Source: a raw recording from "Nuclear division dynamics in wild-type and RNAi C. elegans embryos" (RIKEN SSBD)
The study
A collection of 3D time-lapse recordings of early C. elegans embryos, either wild type (N2) or with one gene silenced by RNAi, made to measure nuclear division dynamics.

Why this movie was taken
It is one recording of many, not chosen for what it shows, and may be uneventful. It shows one embryo after RNAi of eif-3.D (R08D7.3), a gene named for a subunit of translation initiation factor 3. Imaging is label-free DIC: there is no fluorescent marker, and grey levels reflect optical gradients, not the amount of any molecule. The six panels are six focal planes of the same embryo, 3.5 µm apart, in reading order, so a nucleus can pass from one panel to the next; material between or outside these planes may be missed. Scale is 0.158 µm per pixel, making each 400-pixel panel about 63 µm wide. There are 180 frames, 40 s apart, from 0 to 119.3 min; time since fertilisation is not recorded, and anterior is not marked. Frames were shrunk and divided by their median brightness, so overall brightness changes are not meaningful. Seventeen frames are missing and black. RNAi strength in this embryo is not stated.

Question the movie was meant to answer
When and where do nuclei divide in an early embryo after eif-3.D RNAi, and does this differ from wild type?

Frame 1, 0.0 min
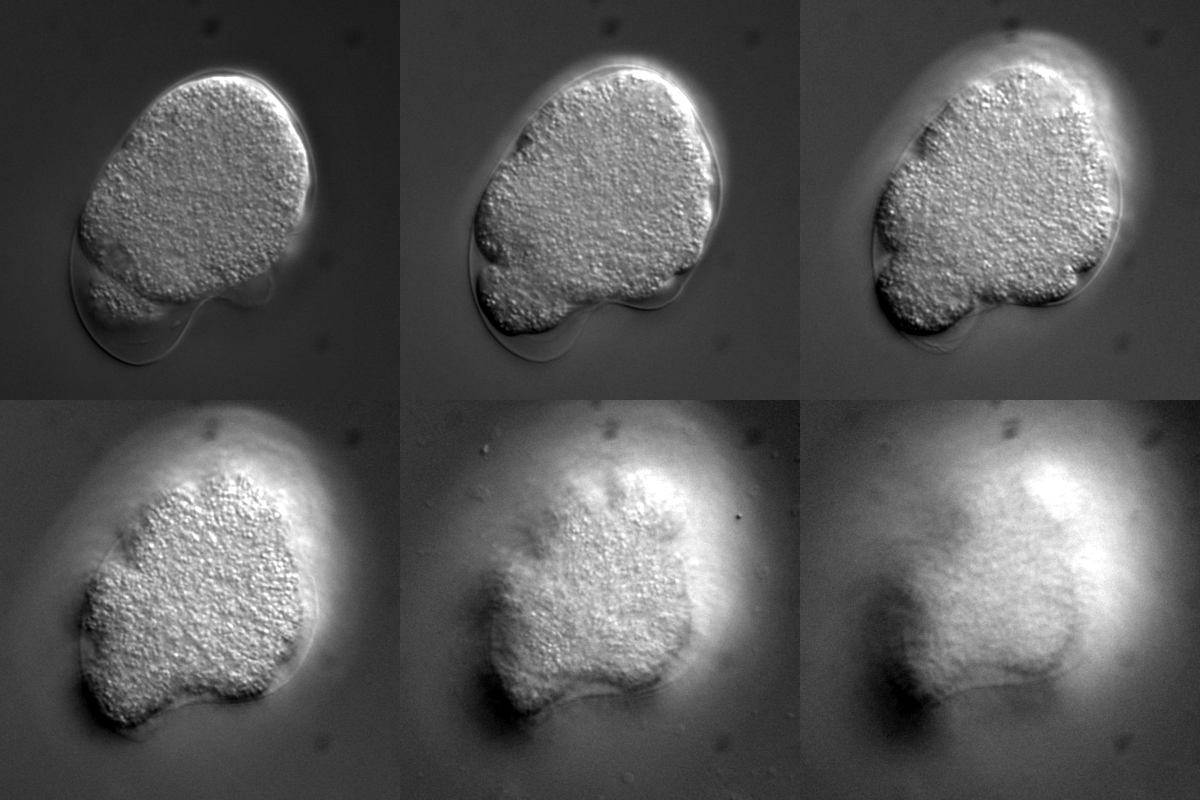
This is an early C. elegans embryo, normally an ovoid cell about 50 by 30 µm inside a stiff eggshell. After fertilisation it finishes meiosis, the maternal and paternal pronuclei meet, and the PAR-polarised zygote divides into a larger AB and a smaller P1. In DIC, yolk and lipid granules make the cytoplasm rough, while nuclei and spindles exclude them and appear as smooth areas. eIF3 helps load the 40S ribosome onto mRNA. Early divisions run largely on maternal mRNA and protein, so depleting a subunit could impair both egg production in the mother's gonad and protein synthesis in the embryo. The recording asks whether, when and where nuclei still divide.

This embryo is already abnormal: it is broad and irregular, with a granular lobe projecting from one end into a loose, bulging envelope that follows its uneven outline. Two other embryos recorded after the same RNAi have ordinary, elongated ovoid envelopes, so the deformity is not a consistent effect of the RNAi. It could be a soft eggshell in this one egg or mechanical damage. Granules fill the main body and no clear nucleus or spindle is resolved, so its cell-cycle stage is uncertain. Shallow indentations along the cortex could be contractile ruffling. The notch at the lobe may be a furrow or only a deformation; without nuclei on either side, I cannot call it a cell division.

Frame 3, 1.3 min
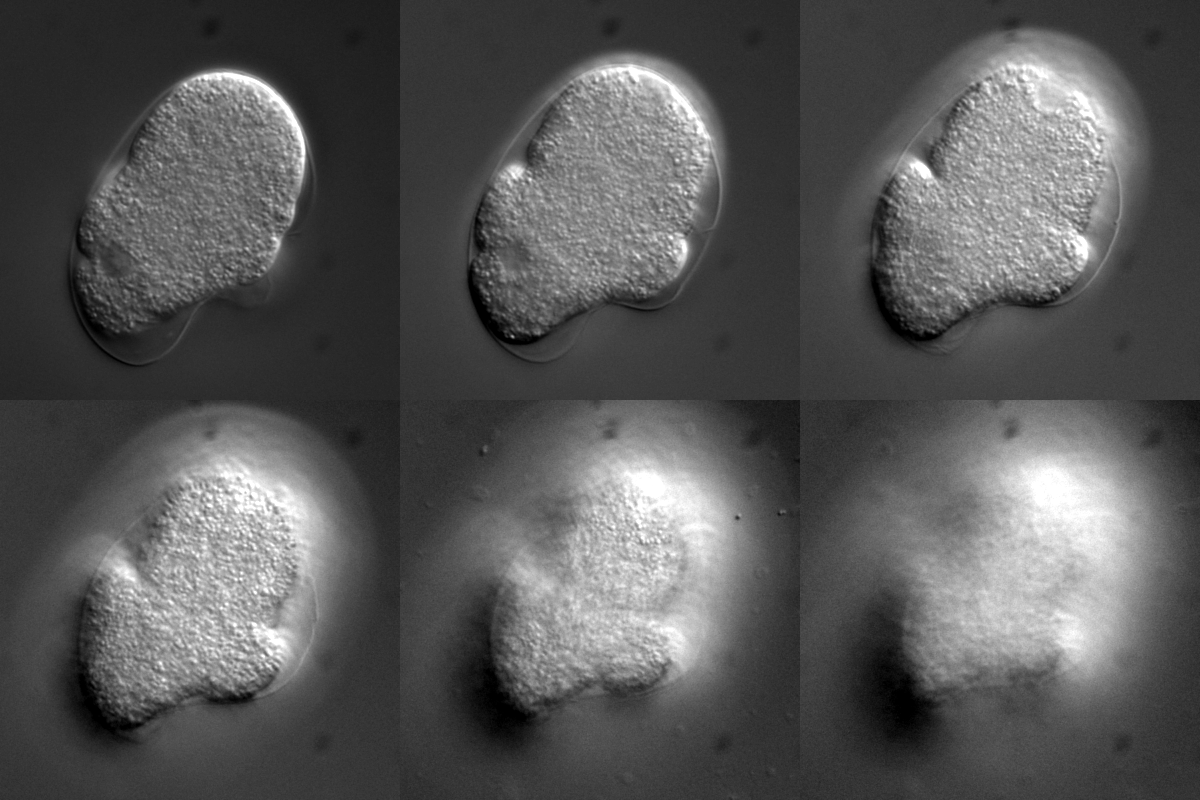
The embryo's cortex is contracting actively and changing its pattern in under two minutes. Several shallow pits on the flanks at first become more pronounced. The cortex then reorganises into deep indentations on opposite sides, while the end away from the lobe becomes smoother and pulls back from the envelope. Actomyosin tension probably drives this, so the cell still has a working contractile cortex despite the RNAi.

The notch beside the lobe shallows as granular cytoplasm broadens it in the upper planes, so the lobe is continuous with the main cell and that notch was a reversible constriction, not cytokinesis.

In wild type, ruffling and pseudocleavage accompany zygote polarisation, with the posterior cortex becoming smooth. The paired indentations could be similar, but the misshapen envelope may also shape them, and early cytokinesis is not excluded. A smoother patch near the lobe and another at the opposite end could be pronuclei, but neither has a clear nuclear outline, and no spindle is visible.

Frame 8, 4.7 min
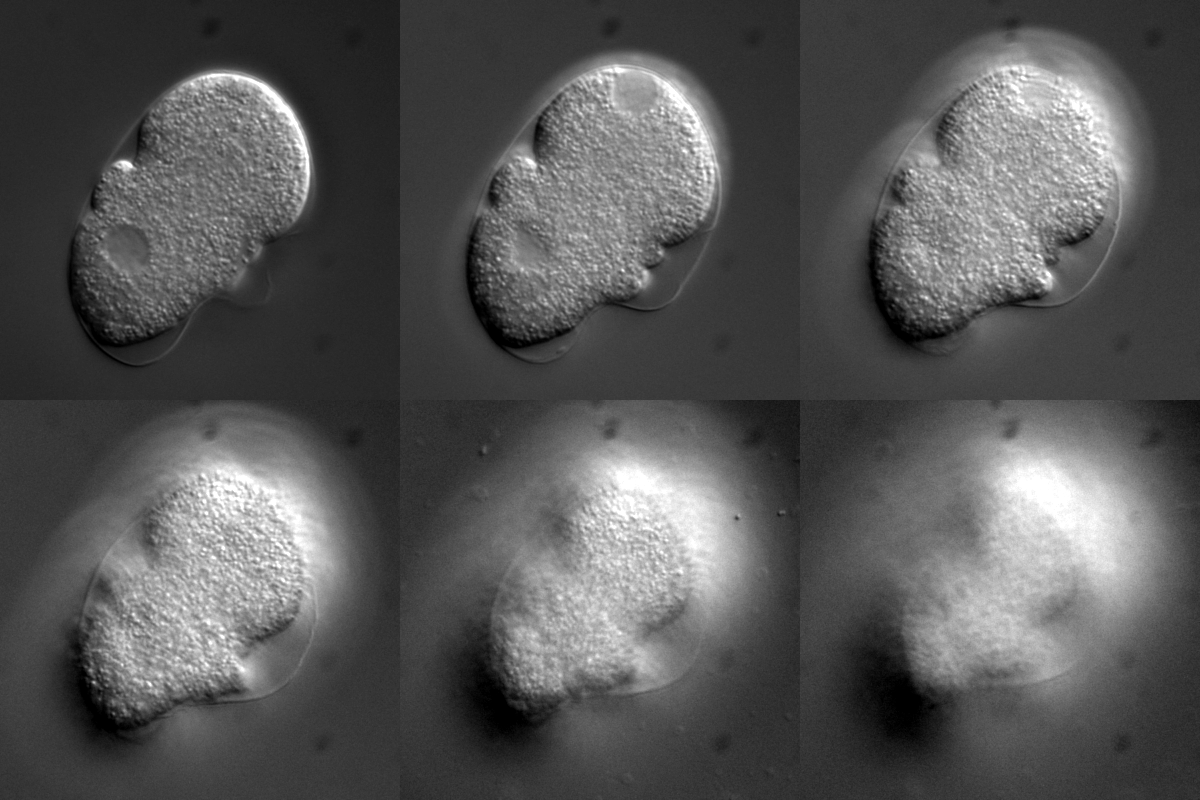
The embryo now looks like a one-cell zygote before its pronuclei meet. The two smooth patches noted earlier have grown into clear-edged, granule-free nuclei of similar size, about 7 µm across, at opposite ends. Pronuclei normally swell like this as they import protein and replicate DNA, so nuclear growth evidently continues despite the RNAi.

The nucleus at the lobe end has shifted slightly inward. The other stays against the opposite cortex, although it is now sharpest one focal plane away from where it was. That cortex is smooth, so this is probably the paternal, posterior pronucleus, and the lobe end is probably anterior.

The cortex has drawn in on both flanks between the nuclei, folding several times on one side and pulling away from the envelope. This best fits pseudocleavage, a transient actomyosin constriction. Cytokinesis after an unseen mitosis would also put a nucleus on each side, but cytoplasm remains broadly continuous; migration or relaxation would settle it.

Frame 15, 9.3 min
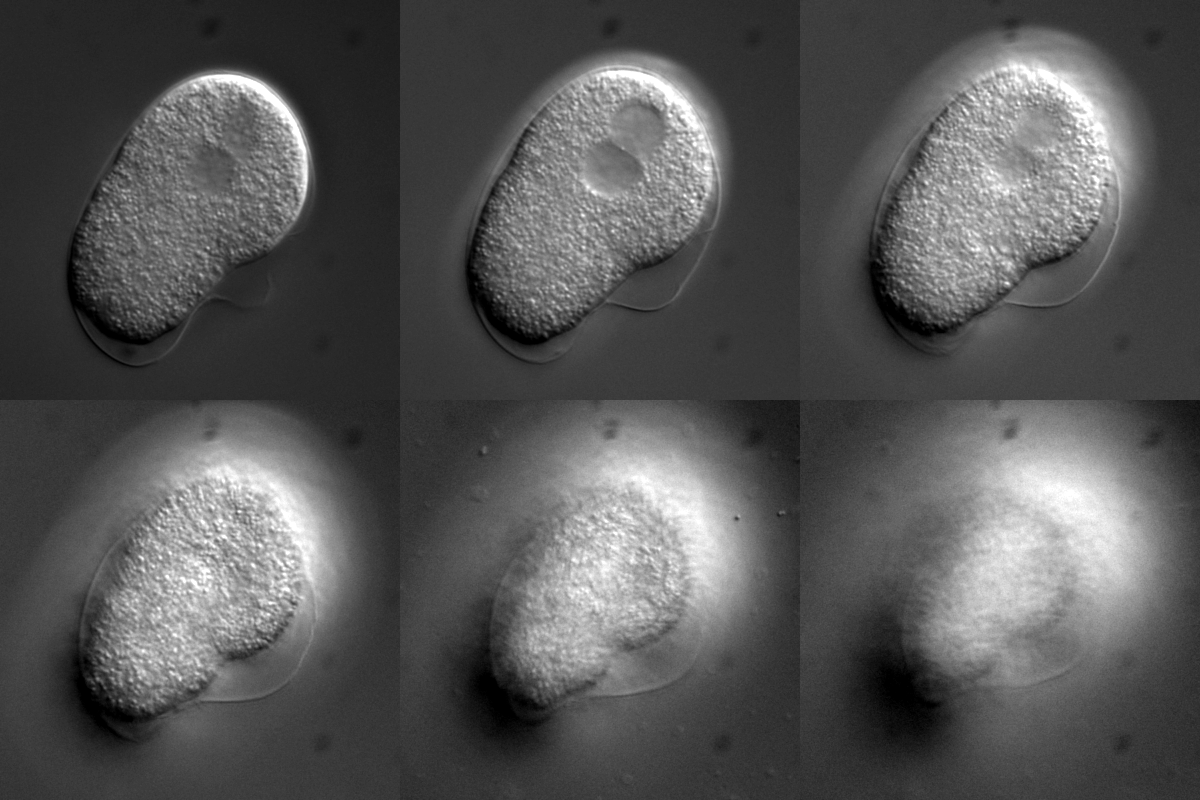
The zygote's two pronuclei have met, and its pseudocleavage furrow has come and gone. Up to 6.7 min the furrow deepened from both flanks, cutting right across the cell in some focal planes while cytoplasm stayed continuous in others. It is still deep at 7.3 min, with the lobe-end pronucleus close up against it. By 9.3 min it has relaxed to one shallow dent and the cortex is smooth, as expected when actomyosin contractility subsides, and that pronucleus has passed through the reopened waist.

The lobe-end pronucleus crept inward at first, then covered roughly 15 µm in the 2.7 min before this frame and now abuts its partner, which moved only about 5 µm from the smooth-cortex end. In wild type, the maternal pronucleus is drawn by dynein along microtubules from the paternal centrosomes, so that machinery probably still works here. This unequal migration supports calling the smooth end posterior. A failed first cytokinesis could also bring two nuclei together, but no mitosis was seen. Both pronuclei are now about 9 µm wide with clear edges, so their envelopes appear intact and mitosis has not visibly begun.

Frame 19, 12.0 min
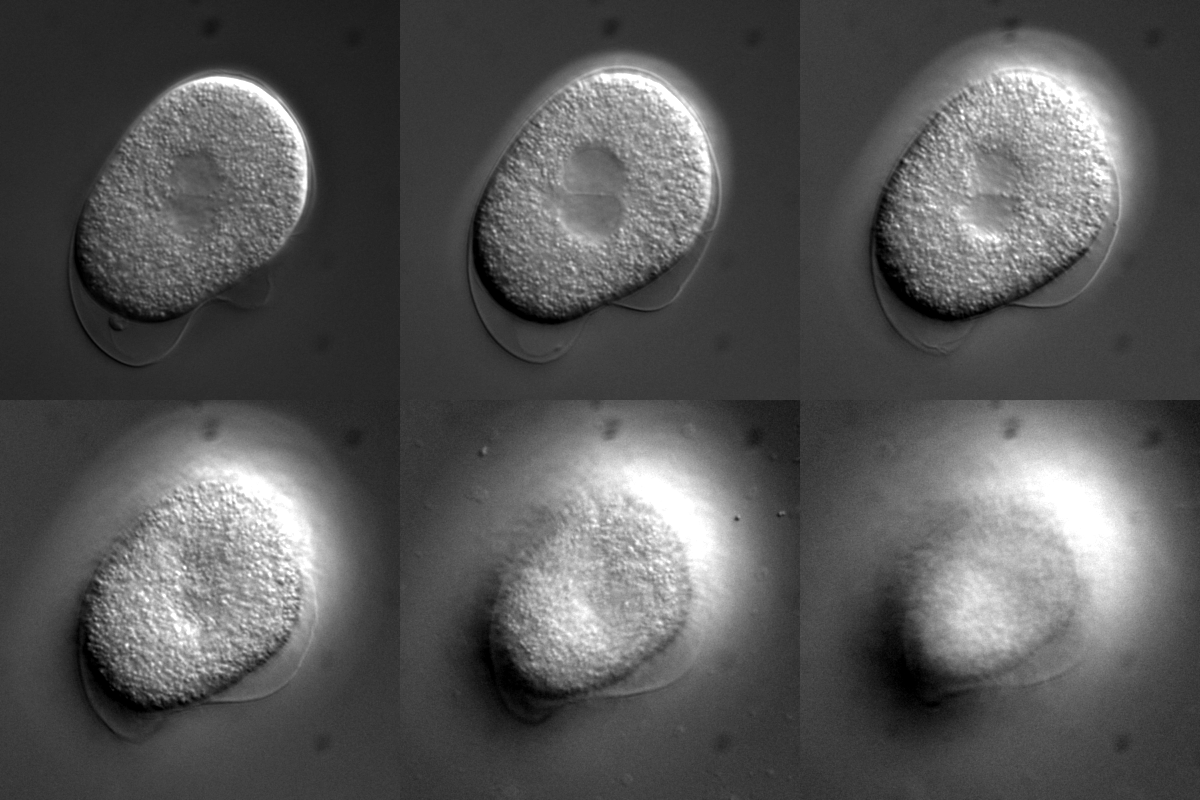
The joined pronuclei have moved to the middle of the zygote and begun to rotate. The pair travelled roughly 8 µm from the posterior end, most of it in the last 1.3 min. The flat boundary between them has swung by about 30° relative to the cell's long axis. In wild type, two centrosomes sit at this boundary, and dynein pulling on their microtubules centres the complex and turns it so the spindle lies along the anterior–posterior axis. That probably applies here, though no centrosomes are clearly resolved and the turn is incomplete. Both pronuclei keep crisp outlines, so their envelopes appear intact, which fits prophase.

Meanwhile the last dent disappeared and the lobe drew in, leaving a rounder cell while the envelope kept its irregular shape. The furrow has therefore fully reversed, supporting pseudocleavage, and the envelope alone does not dictate cell shape. A small round body exposed in the lobe-end gap may be a polar body, which would favour that end being anterior.

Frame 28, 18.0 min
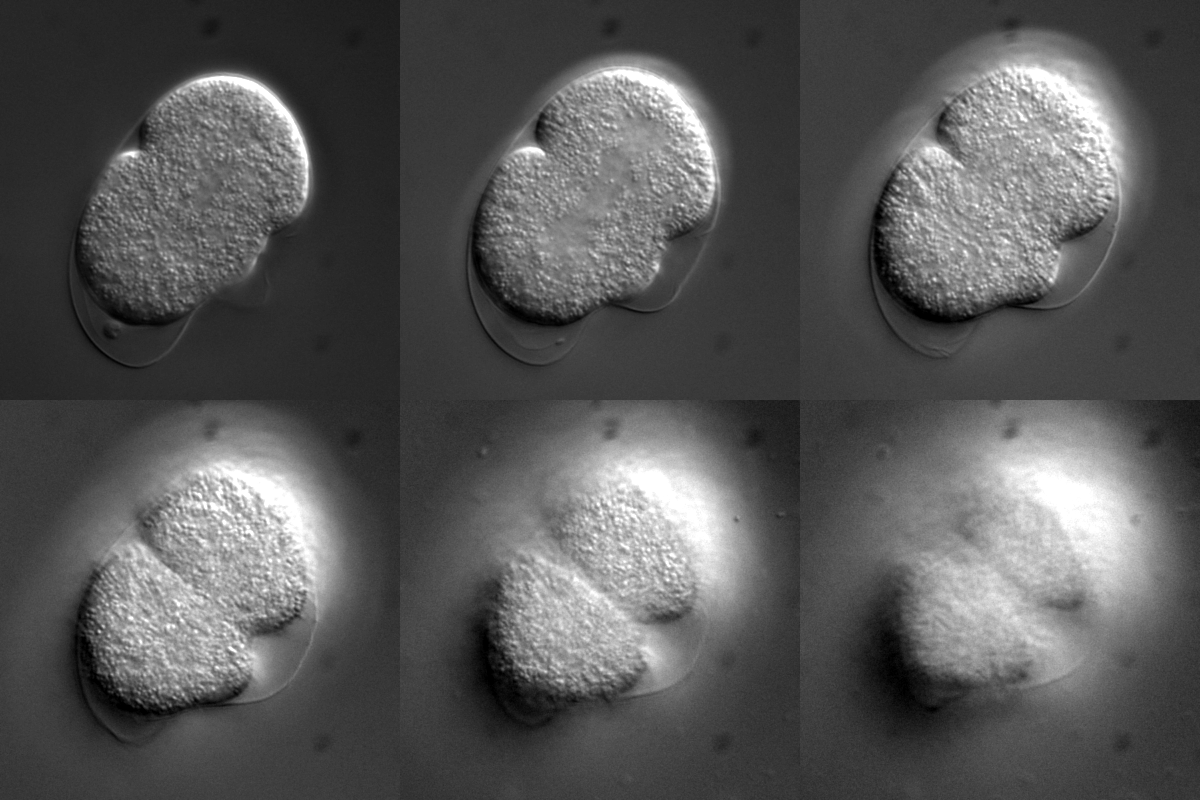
The zygote has gone through its first mitosis and is now in cytokinesis. The pronuclei are still crisp at 12.7 min, but by 13.3 min the boundary between them is gone and their outlines blur, fitting nuclear envelope breakdown. A smaller granule-free zone persists centrally to 16.0 min. By 17.3 min this zone stretches along the cell's long axis, so the spindle has probably finished rotating and is in anaphase, though chromosomes are not resolved.

Both flanks indent by 17.3 min and furrow deeply within another 40 s. Cytoplasm is still continuous in the upper planes but split in the deeper ones, so the actomyosin ring probably closes from one side first, as is common in wild-type zygotes. Coming after pronuclear breakdown, this is true cytokinesis, which strengthens the reading of the earlier furrow as pseudocleavage.

The lobe-end half looks somewhat larger, consistent with prospective AB and hence anterior. Breakdown to furrowing takes about four minutes, the same as in a wild-type embryo filmed the same way, so the RNAi has caused no evident mitotic delay.

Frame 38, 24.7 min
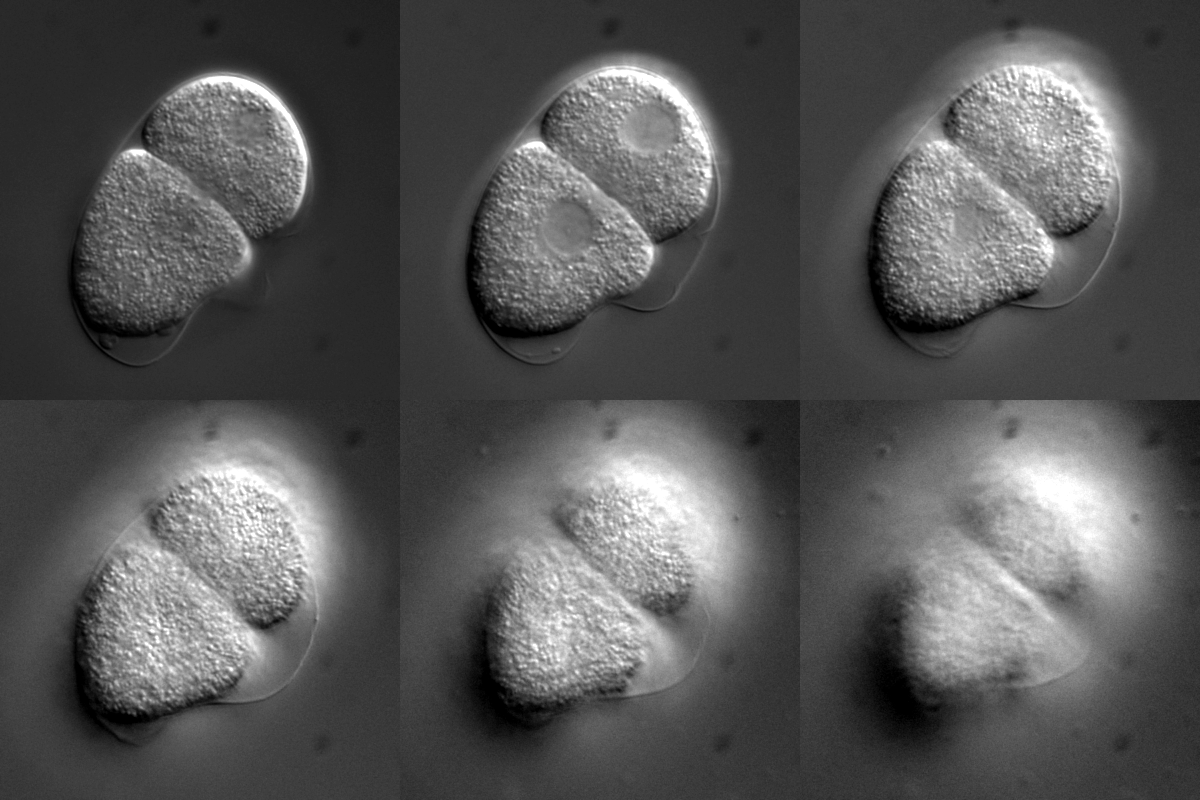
The embryo has completed its first division and both daughters are now in interphase or early prophase. By 20.0 min the furrow splits the cytoplasm in every readable plane, including the upper ones that were still continuous, and the daughters press together along a nearly flat boundary. No regression follows, so the actomyosin ring and membrane closure worked.

Each daughter rebuilds a single nucleus. Vague granule-free patches at 20.0 min become round, sharp-edged nuclei, first clear in the posterior cell at 21.3 min and in the lobe-end cell by 22.7 min, though focus could account for that order. Both swell to about 8–9 µm, probably as reassembled envelopes import protein and DNA replicates. The posterior nucleus shifts about 4 µm away from the boundary, probably carried by its centrosomes and microtubules.

The lobe-end cell is clearly larger, strengthening its identity as AB and the other as P1, although the misshapen envelope could bias size. In wild type AB enters mitosis before P1; neither has visibly done so yet.

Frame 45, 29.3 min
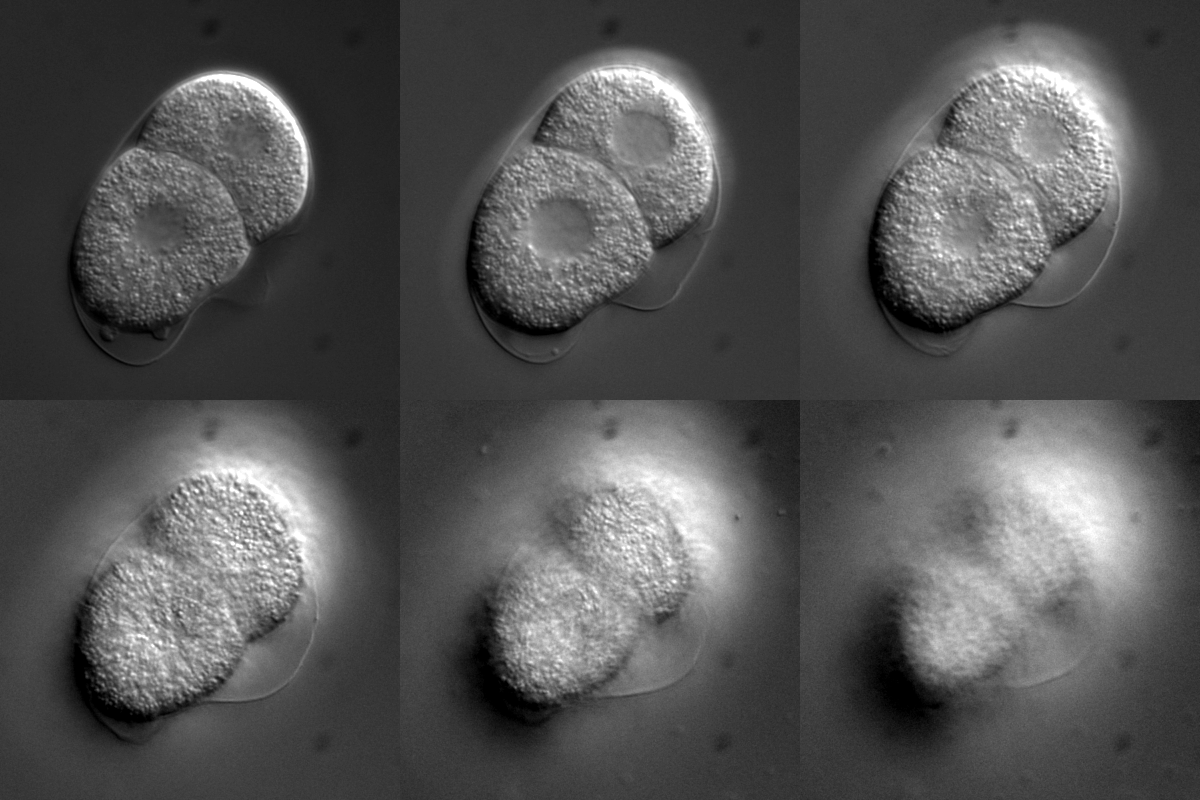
AB is entering mitosis ahead of P1, the wild-type order, which further supports their identities. AB's nucleus enlarges to about 10 µm, and its crisp round outline becomes softer and slightly angular from 28.0 min. This fits late prophase or envelope breakdown, but granules have not invaded the clear area and neither chromosomes nor a spindle are resolved, so the exact stage is uncertain.

AB also changes shape. It is angular with a flat boundary at 26.0 min, but by 28.0 min it is rounded and bulges into P1, and it stays so. Mitotic cells commonly round as actomyosin raises cortical tension and internal pressure. AB probably now outpushes P1, whose side of the boundary has become concave. The envelope barely changes, so the force most likely comes from the cells.

P1's nucleus grows only slightly and keeps a clear edge, so P1 probably remains in interphase or prophase. In wild type this lag reflects AB's larger size and unequal inheritance of cell-cycle regulators; the RNAi has evidently not abolished the asynchrony.

